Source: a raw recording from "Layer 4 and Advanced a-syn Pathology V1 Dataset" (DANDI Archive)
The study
Alpha-synuclein preformed fibrils, which seed Lewy-like aggregates, were injected into mouse primary visual cortex (V1), and neuronal calcium was imaged there in vivo, in layer 4 at 3-6 months after injection and in another mouse line at a later stage. The files do not say whether this mouse received fibrils or was a control.

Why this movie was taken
It is one of many recordings collected to follow V1 activity; nobody chose it for what it shows. It is a visual stimulation run (labelled DG, read as drifting gratings) in a live Scnn1a-Cre:GCaMP8s mouse, 3 months after injection; stimulus times are not stored. Two-photon imaging of GCaMP8s, targeted mainly to layer 4 excitatory neurons: it brightens when they fire and does not label aggregates. Left: fluorescence, fixed contrast. Right: same field, rise above each pixel's 30th percentile in this clip (dF/F), black 0% to white +99%; fine speckle is noise, embossed edges are tissue motion. Imaged at 10 Hz; 4 raw frames averaged per movie frame (0.4 s), 150 frames, 59.6 s, excerpted from raw frames 660-1259 of 1500. Rigidly aligned and smoothed; no bleaching correction. Scale not recorded; orientation may be rotated or mirrored.

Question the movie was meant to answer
Which labelled neurons, if any, change in calcium signal during the visual stimulation run, when, and are changes isolated or shared between cells?

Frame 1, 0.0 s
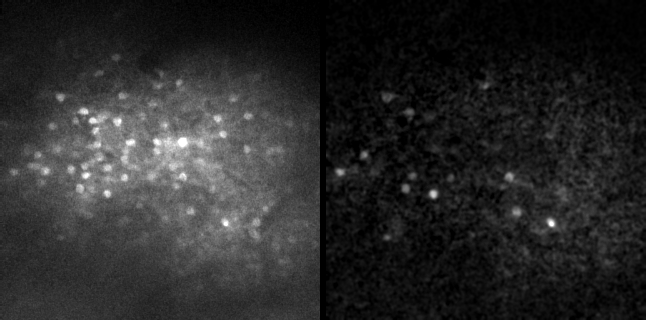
The labelled cells are mainly excitatory neurons of layer 4, the main thalamic input layer of mouse V1. In other work, these cells combine thalamic drive with local excitation and inhibition, and many respond selectively to a grating's orientation or direction, so each stimulus recruits only a subset. Spikes open voltage-gated calcium channels; calcium then binds GCaMP8s, which brightens quickly and fades more slowly, so each flash reports recent firing. This run asks which cells respond, and whether together, in cortex that may or may not have been seeded with alpha-synuclein fibrils; aggregates themselves are invisible here.

The population is already in a sparse active state. Dozens of somata stand out in fluorescence, but only about a dozen are clearly above their own baseline, two of them strongly. These active cells are scattered among quiet neighbours rather than forming one cluster. The brightest soma, near the centre of the labelled patch, shows almost no rise, so its brightness probably reflects high indicator content or steadily high calcium rather than a transient. The diffuse glow between somata, probably dendrites, axons and out-of-focus cells, is near baseline too. Because stimulus times are missing, these signals could be grating responses, spontaneous firing, or calcium decaying from spikes before the clip.

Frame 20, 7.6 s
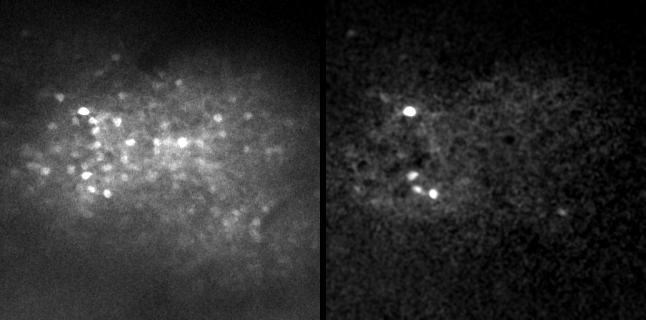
The population first falls quiet, then a small group of neurons fires together. Most of the initially active cells fade within about 1.2 s, including the strong one at the far edge of the patch, so their firing had probably stopped or slowed sharply. One soma fades with them but then surges again on its own, from about 35% above its baseline at 1.2 s to almost 90% at 2.8 s, and declines to about 40% by 5.2 s. That return is far larger than the small background rise, so this cell probably fired a second bout.

Between 6.0 and 7.6 s, that cell brightens again along with two close neighbours and a fourth, more distant soma that becomes the strongest. One neighbour leads, already climbing at 6.0 to 6.4 s, and the distant cell joins last, near 7.2 s, so the onsets are not strictly simultaneous. Most other cells, including the steadily bright central soma, stay near baseline. Such selective co-activation suggests shared input, perhaps a grating or retinotopic location these cells prefer, with local excitation helping; a spontaneous event would look similar. The faint glow around the group may be neuropil activity or out-of-focus light.

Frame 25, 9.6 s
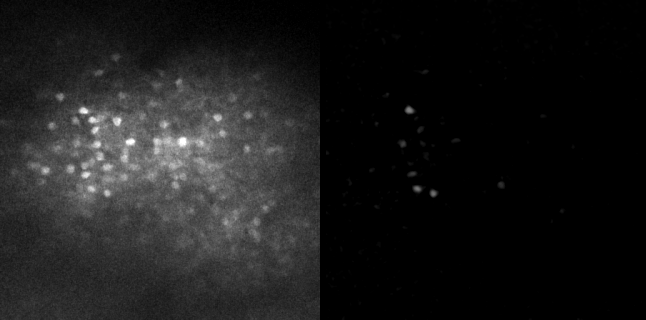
The co-active group now winds down cell by cell, while two more neurons join late. In the close trio, one soma drops sharply by 8.0 s and the other two decline more gradually. The more distant, strongest soma stays bright to about 8.4 s, then fades too. Firing therefore probably stopped at different times, though indicator level and calcium clearance also shape each decay. A soma between the trio and the strongest cell brightens at 8.0 s, and another, well away from the group, rises at 8.4 to 8.8 s; both are dim by 9.6 s. This staggered recruitment could reflect different phase preferences within a drifting grating, a stimulus change, or spontaneous firing.

The faint background also falls to baseline between 8.4 and 9.2 s, right across the field. It drops most where labelled tissue is brightest, by about 15%, and much less in absolute terms at the poorly labelled margins. An even wash of light from a stimulus screen would not scale that way. Pooled calcium in neuropil and out-of-focus cells fits better, although a focus change could contribute. That shared drop probably exaggerates part of the fading.

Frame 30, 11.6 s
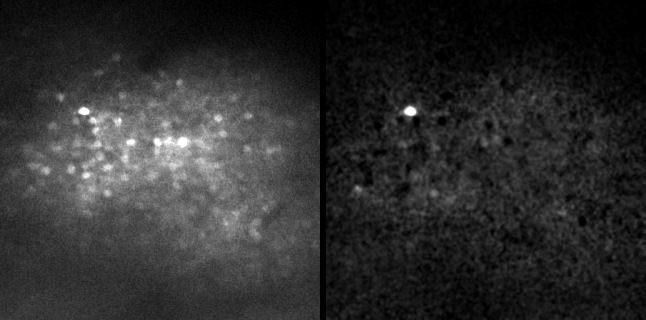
The neuron that was strongest in the group at 7.6 s now fires again, this time almost alone. Its soma was still modestly elevated at 9.6 s, reached a low at 10.0 s, then climbed through 10.8 and 11.2 s to the brightest signal in the field. GCaMP8s rises in well under a second after a brief burst, so this climb of more than a second probably reflects continued or accelerating spiking. The close trio that fired with it earlier has not rejoined strongly, so their coupling is loose; selective tuning to a grating fits, though spontaneous bursting remains possible. Another soma at the same side of the patch brightens weakly from 10.8 s.

The patch-wide glow returns at 10.8 s, dips, then strengthens at 11.6 s. Several somata stand out as dark because they barely brighten while the tissue around them rises by a quarter or more from its trough. That is what quiet cells surrounded by active neuropil would look like; in other work V1 neuropil is coherent across at least 200 micrometres (PMC5519560). A small focal shift could add to it. The strong cell kept rising through the dip, so neither explains its signal; the weaker changes remain uncertain.

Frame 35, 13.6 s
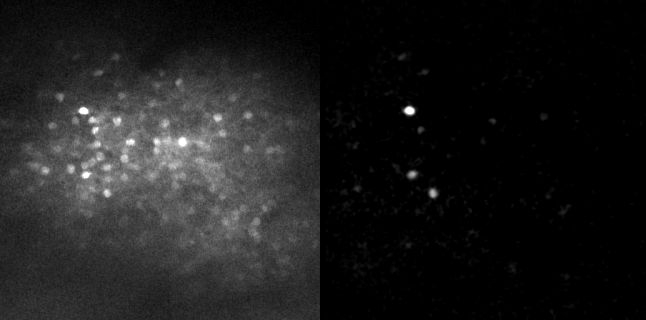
The strong neuron probably keeps firing, and two members of the close trio that fired with it at 7.6 s now join it again. Its signal remains at or near the display ceiling for the full 2 s, too long for GCaMP8s decay from one brief burst to be the likely cause, although clipping hides any modest rise or fall. One recruit was already elevated at 11.6 s; the other becomes clear by 12.4 s. Both strengthen to 13.2 s, then ease. The trio's third cell, which led the earlier event, stays weak. Three of the original four firing together twice makes shared drive more plausible, from a preferred grating or from a spontaneous ensemble, while the missing cell and the staggered onsets show that the sharing is partial.

The patch-wide glow collapses between 12.8 and 13.2 s while both recruits brighten, so their rise is not simply part of that glow. The dark somata blend back into their surroundings as it fades, and the pair beside the steadily bright central cell loses brightness with it. Several weaker cells, including one that appeared at 12.0 s, fade too; their firing is less certain.

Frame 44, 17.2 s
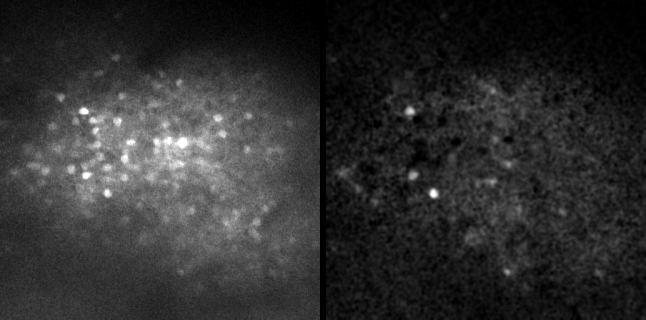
Activity now passes from the long-firing neuron to one of its recruits. The strong cell stays near the display ceiling to about 16.4 s, then falls clearly by 17.2 s, so its firing has probably slowed after about 5 s of sustained drive. Both recruits weaken to about 15.6 s and then revive. One becomes the strongest signal in the field by 16.8 s, while the other regains less. Their second rise argues for renewed spiking rather than slow decay, and the opposite course of the first cell suggests these neurons only partly share input, perhaps through different stimulus preferences. Two other somata at the same end of the patch brighten from 14.4 to 15.2 s, then fade.

The glow returns weakly at 14.8 s, dips, and is strong by 17.2 s. Again some somata look dark because they hold near their earlier level while the tissue around them brightens by about a quarter, as quiet cells within active neuropil would; a slight focal shift could help, and the faint new spots that appear with the glow are uncertain. The leading recruit was weakening during the 14.8 s glow, so its later surge does not simply follow that signal.

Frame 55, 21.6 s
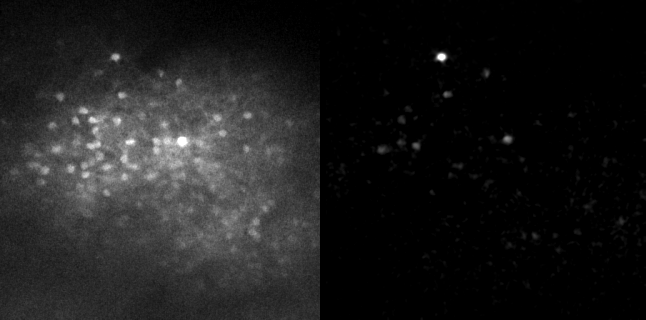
The active ensemble now turns over: the three overlapping neurons fade and firing moves to other cells at the patch edge. All three decline unevenly from about 17 s and are near baseline only by 21.6 s, slower than indicator decay alone is likely to be, so their firing probably tapered rather than stopping at once. A different soma is brightest at 20.0 s and already weaker at 20.8 s, fitting a brief burst. By then a neuron farther out dominates, and its dendrites show as thin processes radiating from the soma. Spikes propagating back into the dendrites could load them with calcium, but a small image displacement at 20.8 s shows the tissue is also moving, so the branches may partly have shifted into focus.

The glow, strong again to 20.8 s, vanishes by 21.6 s along with the visible dendrites. The soma stays bright, which supports real firing. The central cell, steady until now, rises at 20.8 s, peaks at 21.2 s and stays modestly elevated at 21.6 s without the glow; it may be weakly active, so its brightness need not mean saturated indicator. A new grating could explain the handover, but so could spontaneous firing.

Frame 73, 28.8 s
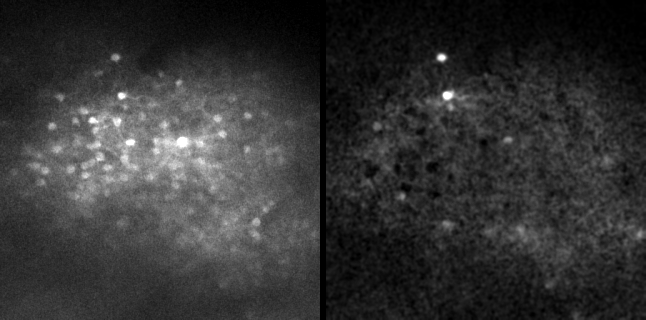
The outermost neuron keeps firing while other cells join it on their own schedules. Its signal stays near the display ceiling for almost the whole 7.2 s, through several rises and falls of the glow, so neither GCaMP8s decay nor focus alone explains it well. Its nearest active neighbour, the cell that flashed at 20.0 s, fires in separate bouts: it surges at 24.0 s, fades by 25.6 s, peaks again at 26.8 to 27.2 s, dips near 28.0 s and surges a third time at 28.8 s. The middle bout is strong at 27.2 s with the glow gone, which supports renewed spiking. Its side process is clearest with the glow, so active neuropil or a focal shift may help reveal it.

The central bright cell peaks separately at 24.4 to 25.2 s and declines by 27.6 s, a firmer sign that it is active and its indicator unsaturated. A soma on the far side of it peaks earlier, at 23.2 s. These differing time courses suggest distinct tuning or spontaneous firing rather than one shared drive. A diffuse patch across the field persists even at 27.6 s, possibly local neuropil activity or out-of-focus cells.

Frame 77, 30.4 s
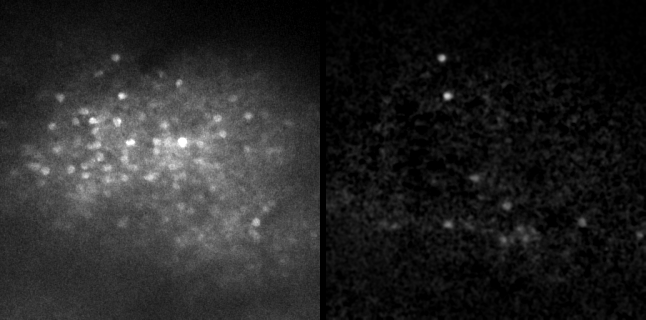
Firing now eases in the two dominant neurons and spreads weakly to a scattered set of cells across the patch. The outermost neuron and its neighbour stay near the display ceiling to about 29.6 s, then fall together by 30.4 s, so their spiking has probably slowed. The central bright cell returns almost to baseline by 29.6 s. One recruit on the far side of the patch appears at 29.2 s, and two between it and the fading pair become clear at 30.0 s. All three outlast the glow, which is nearly gone at 30.4 s, so real firing is more likely than focus alone, though their rises are modest.

As the glow clears, part of the diffuse patch noted at 28.8 s resolves into a few small spots, favouring weakly active or slightly out-of-focus cells over neuropil alone. The overlapping handover could reflect changing grating drive or spontaneous activity; the lost glow exaggerates the dimming.

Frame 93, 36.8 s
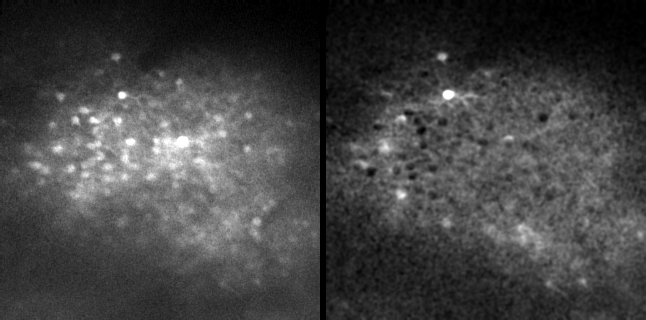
The neighbour of the outermost neuron fires in separate bouts rather than continuously. Its signal is weak at 31.6 s, strong at 32.4 s, nearly gone by 34.8 s and back at the display ceiling by 36.8 s. Both surges coincide with the glow, yet the cell is dim during the weaker glow at 34.8 s, so renewed spiking is likely, with focus perhaps adding to it. The outermost neuron rises and falls alongside it but less strongly, suggesting partly shared input; repeated grating drive or spontaneous bursts would both fit.

The scattered recruits mostly fade. A soma in the crowded side of the patch brightens at 34.8 s and, like one in the diffuse patch, remains visible at 35.6 s without the glow, supporting real activity in both.

At 36.8 s the glow is the strongest of this interval, about a third above baseline. Many somata look dark only because they brighten less than the tissue around them, as quiet cells amid active neuropil would. A bright rim on just one side of the central cell and a small displacement shared by most of the patch do indicate tissue movement, so the neighbour's newly visible dendrites may reflect calcium entry, a focal shift, or both.

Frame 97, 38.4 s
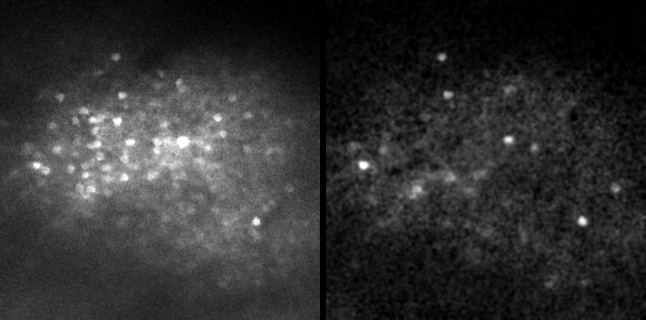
Firing now shifts from the outermost neuron's neighbour to separate cells on opposite sides of the patch. The neighbour declines over about 1.6 s, its dendrites already lost from view, so its bout is probably ending. A soma at the edge of the crowded side becomes bright at 37.2 s. Another in the sparse region across the patch jumps from near baseline to the display ceiling at 37.6 s, fitting an abrupt burst. Both remain bright at 38.4 s as the glow collapses, which argues for real firing.

The central cell builds more gradually from 37.6 s, with a dimmer cell beside it. Its signal is now a rounded soma rather than the earlier one-sided rim, supporting renewed activity rather than movement alone.

Near-coincident onsets in distant cells fit the intermingled tuning known from mouse V1, where a grating can recruit scattered neurons; a spontaneous event remains possible. Weak signals on the crowded side are less certain.

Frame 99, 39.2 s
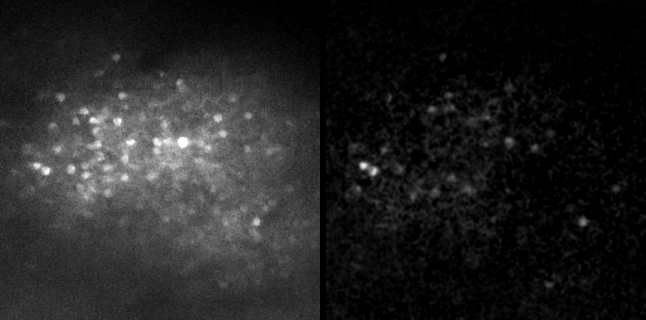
The active set narrows to two touching neurons at the edge of the crowded side as most other cells wind down. The soma already firing there stays bright, and its immediate neighbour, near baseline at 38.4 s, lights up by 38.8 s and is still strong at 39.2 s. It rises while the glow and most somata dim, and the first cell does not brighten in step, so new spiking explains it better than focus or spill-over light. The lag could reflect different phase preferences or thresholds under partly shared input, or local excitation, which calcium imaging cannot separate.

The cell in the sparse region across the patch falls from the display ceiling to a modest signal within 0.8 s, fitting indicator decay after the abrupt burst suggested earlier. The central cell and its dim companion fade more gently but persist without the glow, supporting real activity. Weak spots left in the crowded side remain uncertain.

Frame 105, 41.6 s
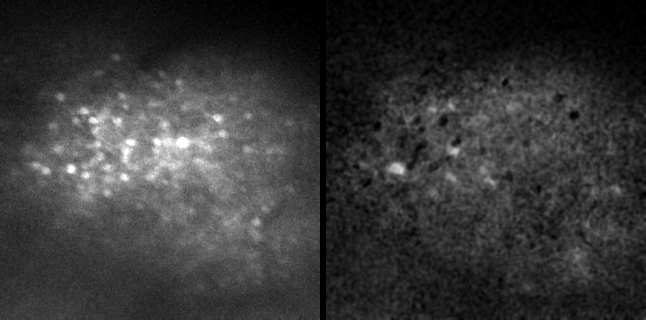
The population falls nearly silent, then a different neuron starts firing close to the pair that has just stopped. From 39.2 to 40.4 s the two touching neurons fade together, and the cell in the sparse region continues its slow decline, a course that fits GCaMP8s clearing after spiking ends. The whole field drops too, margins included, which exaggerates the quiet. When the background recovers at 40.8 s, however, the pair stays weak, so their bout has probably ended.

A soma just inside the pair, toward the crowded side, is slightly elevated from 40.8 s and becomes the strongest signal by 41.6 s. Its rise far exceeds the background's, so new spiking is likely, although its stretched outline suggests that movement or a second overlapping cell contributes. Firing has thus passed between nearby cells, perhaps through different grating preferences or spontaneously.

By 41.6 s the glow is strong. The dark somata within it are quiet cells that brighten less than the tissue around them; none clearly dims, so neuropil activity is a better explanation than a focal shift alone. The other bright spots, including one beside a dark soma, are still uncertain.

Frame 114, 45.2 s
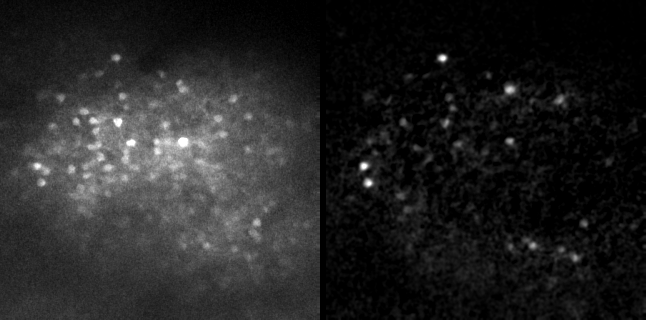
A brief lull gives way to a wider recruitment, with several scattered neurons firing over the same few seconds. The soma that led at 41.6 s is near its surroundings by 42.4 s, fitting a short burst. By 43.2 s the outermost neuron, silent since about 40 s, jumps to the display ceiling again, and it is still bright at 45.2 s, so its firing probably continued beyond one burst. Its faint processes show with the glow, so dendritic calcium and a focal shift remain hard to separate.

The central cell and a neighbour also brighten at 43.2 s; the neighbour fades first. The sparse-region soma that burst at 37.6 s peaks again, more weakly, at 44.0 s. By 44.8 to 45.2 s, another soma near the far edge, a close pair at the crowded edge and a string of weaker cells stand out as the glow disappears. The stronger of that pair is one of the two touching cells active at 38.8 s. A small displacement at 44.4 s shows some movement, but these signals persist after it, which supports real activity. The staggered onsets suggest partly shared input, perhaps a grating, rather than one synchronous event, though spontaneous firing remains possible.

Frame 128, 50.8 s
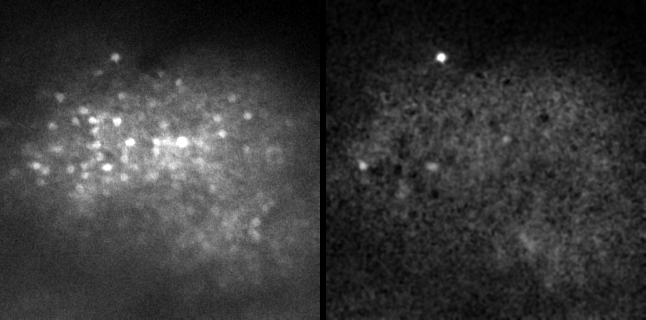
The wide recruitment breaks up, and firing continues in a few neurons on separate schedules before the isolated outermost cell fires again. From 45.2 to 48.0 s that cell, the strong soma across the patch and the string of weaker cells fade. The whole field drops below its usual background, margins included, so their decline is exaggerated, but they stay weak when the background returns at 48.8 s, so most bouts have probably ended.

The close pair at the crowded edge does not act as a unit. One soma leads at 46.0 s and the other at 47.2 s, then the first regains the lead by 49.2 s. This suggests only partly shared input, although movement could contribute. A crowded-side soma lights up within one 0.4 s step at 47.6 s against a dark background, which favours real spiking, then gradually fades.

The isolated cell stays faint through the 48.8 s glow, then reaches the display ceiling at 50.4 s and holds it at 50.8 s, so a new burst is likely. The glow is strong again, and the somata that look dark in it are not dimming; they brighten less than the tissue around them. The diffuse streak in the sparser region is uncertain.

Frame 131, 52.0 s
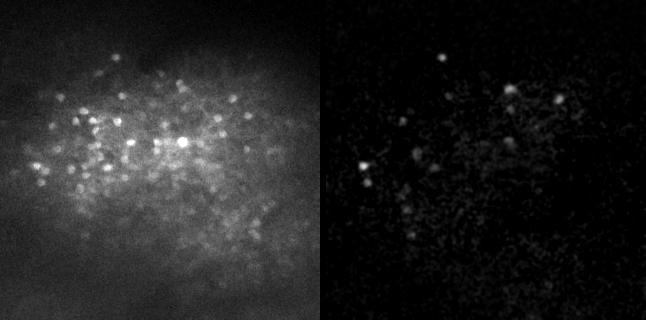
Firing shifts from the isolated edge neuron to a scattered set of cells around the patch. The isolated cell stays bright to 51.2 s, then drops to a modest signal by 52.0 s, as expected when GCaMP8s clears after a burst ends, although the falling background adds to the drop.

Two somata elsewhere on that margin join on different schedules: one is already strong at 51.6 s, while the other is faint then and brighter at 52.0 s. At the crowded edge, an already active soma strengthens and a near neighbour lights up at 51.6 s. These cells hold or gain signal while the glow collapses, so new spiking is likely. Widely separated cells joining within about 0.8 s suggests partly shared drive, from a grating or a spontaneous event.

The central cell and a string of crowded-side somata are only weakly elevated, and movement may contribute. The diffuse streak vanishes with the glow, giving no support for local firing there.

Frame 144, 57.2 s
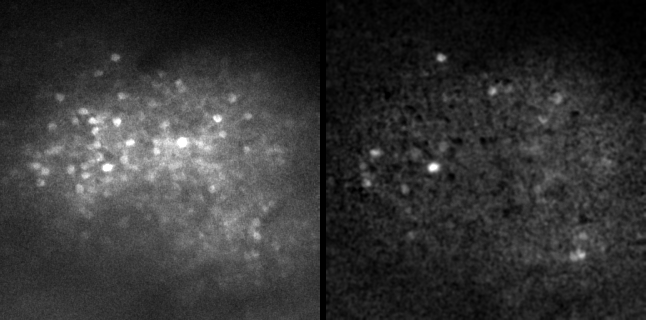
Firing contracts from the scattered set seen at 52.0 s, returns to the outermost neuron, then concentrates in one crowded-side neuron. The two marginal somata that had just joined dim by 52.8 s. Much of this drop is shared with the whole field, but one stays weak when the background returns, so its bout has probably ended. The outermost neuron, the same cell that burst at 43.2 and 50.4 s, climbs back to the display ceiling at 54.8 to 55.2 s and is still bright at 55.6 s, while the background falls to its darkest. That favours real firing, and faint processes visible with little glow favour calcium in its dendrites.

The crowded-side neuron that lit up at 47.6 s strengthens at 53.6 s, eases, then reaches the display ceiling at 56.4 s and stays there at 57.2 s. Its surge far exceeds the modest background rise, so renewed, continuing spiking is likely. At the crowded edge, activity passes from the former leader to a near neighbour. These separate schedules suggest different tuning or spontaneous bursts.

A close group in the sparse region appears at 54.4 s, vanishes at 55.6 s, then returns and peaks near 56.8 s, before the glow is strong at 57.2 s. Real firing is therefore plausible, though the signal is modest.

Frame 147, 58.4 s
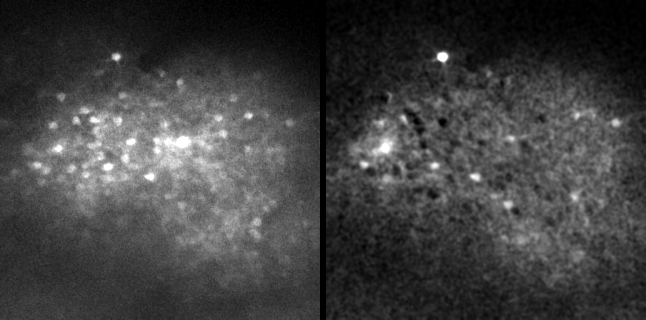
Firing moves off the dominant crowded-side neuron, while the isolated edge cell and a neuron at the crowded edge surge. The former leader holds to 57.6 s, then fades through 58.4 s although the glow strengthens, so its bout is probably ending. The isolated cell, the same outermost neuron that burst at 43.2, 50.4 and 54.8 s, climbs to the display ceiling by 58.0 s and stays there; the unequal gaps show no steady rhythm. Its processes again show with the glow, so backpropagating spikes and a focal shift both remain possible.

At the crowded edge, a soma lights up at 58.0 s beside an already active cell and outshines it by 58.4 s. A halo around it could be active neuropil or out-of-focus cells, more local than the patch-wide glow. Another soma appears abruptly at 58.0 s and persists, fitting a burst. Many crowded-side somata stay dark because they brighten less than the tissue around them. A small image displacement at 58.4 s does show movement, which may add to both new signals.

The sparse-region group fades as the glow grows, so it does not simply track that glow, which again makes real firing plausible.

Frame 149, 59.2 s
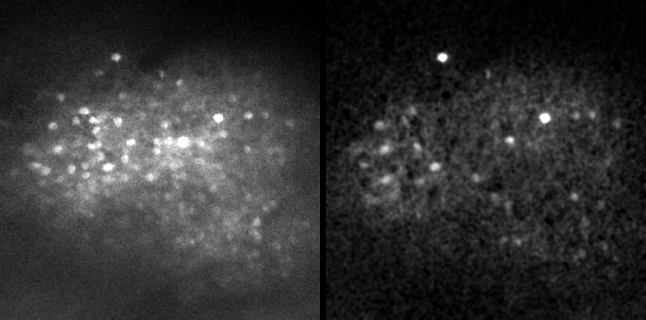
One neuron now fires abruptly on the sparser side of the central cell, while activity at the crowded edge subsides. Its soma is only faintly elevated at 58.4 s, rises at 58.8 s and reaches the display ceiling by 59.2 s, as the glow collapses and many somata dim, so a new burst is much likelier than focus. The central cell peaks slightly earlier, at 58.8 s, and partly retains its signal. The isolated edge cell stays at the ceiling without the glow, which supports continued firing, although its processes disappear again.

The crowded-edge soma that had surged weakens, and its halo fades with the glow. Movement may have added to that surge, but part of the soma's signal outlasts the halo, so some real firing is likely. A few weaker crowded-side cells remain elevated.

The clip thus ends as it ran: mostly isolated bouts, with some overlap between scattered cells. That suits selective grating responses, but without stimulus times spontaneous firing fits too, and nothing here reveals whether fibrils altered it.

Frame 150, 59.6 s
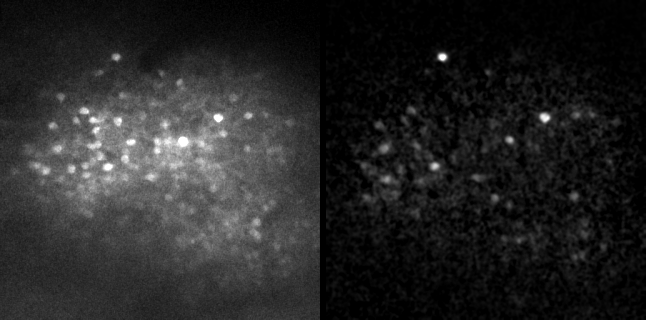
The same small set of neurons stays active as the clip ends, with no clear new recruit. The neuron that burst at 59.2 s is still strong but slightly below its peak. Its spiking may have slowed or stopped, since one 0.4 s step is too short for GCaMP8s decay to tell these apart, and the falling background adds to the dip. The isolated edge cell also remains strong, extending the bout that began around 58.0 s.

The central cell and a bright crowded-side soma keep a rounded, moderate signal while the glow between cells sinks to baseline. This supports real somatic activity in both, rather than background light. Several weaker crowded-side cells fade with the glow, so their decline need not mean that firing stopped. One faint soma below the central cell stands out slightly more, but the change is too small to call a new response.

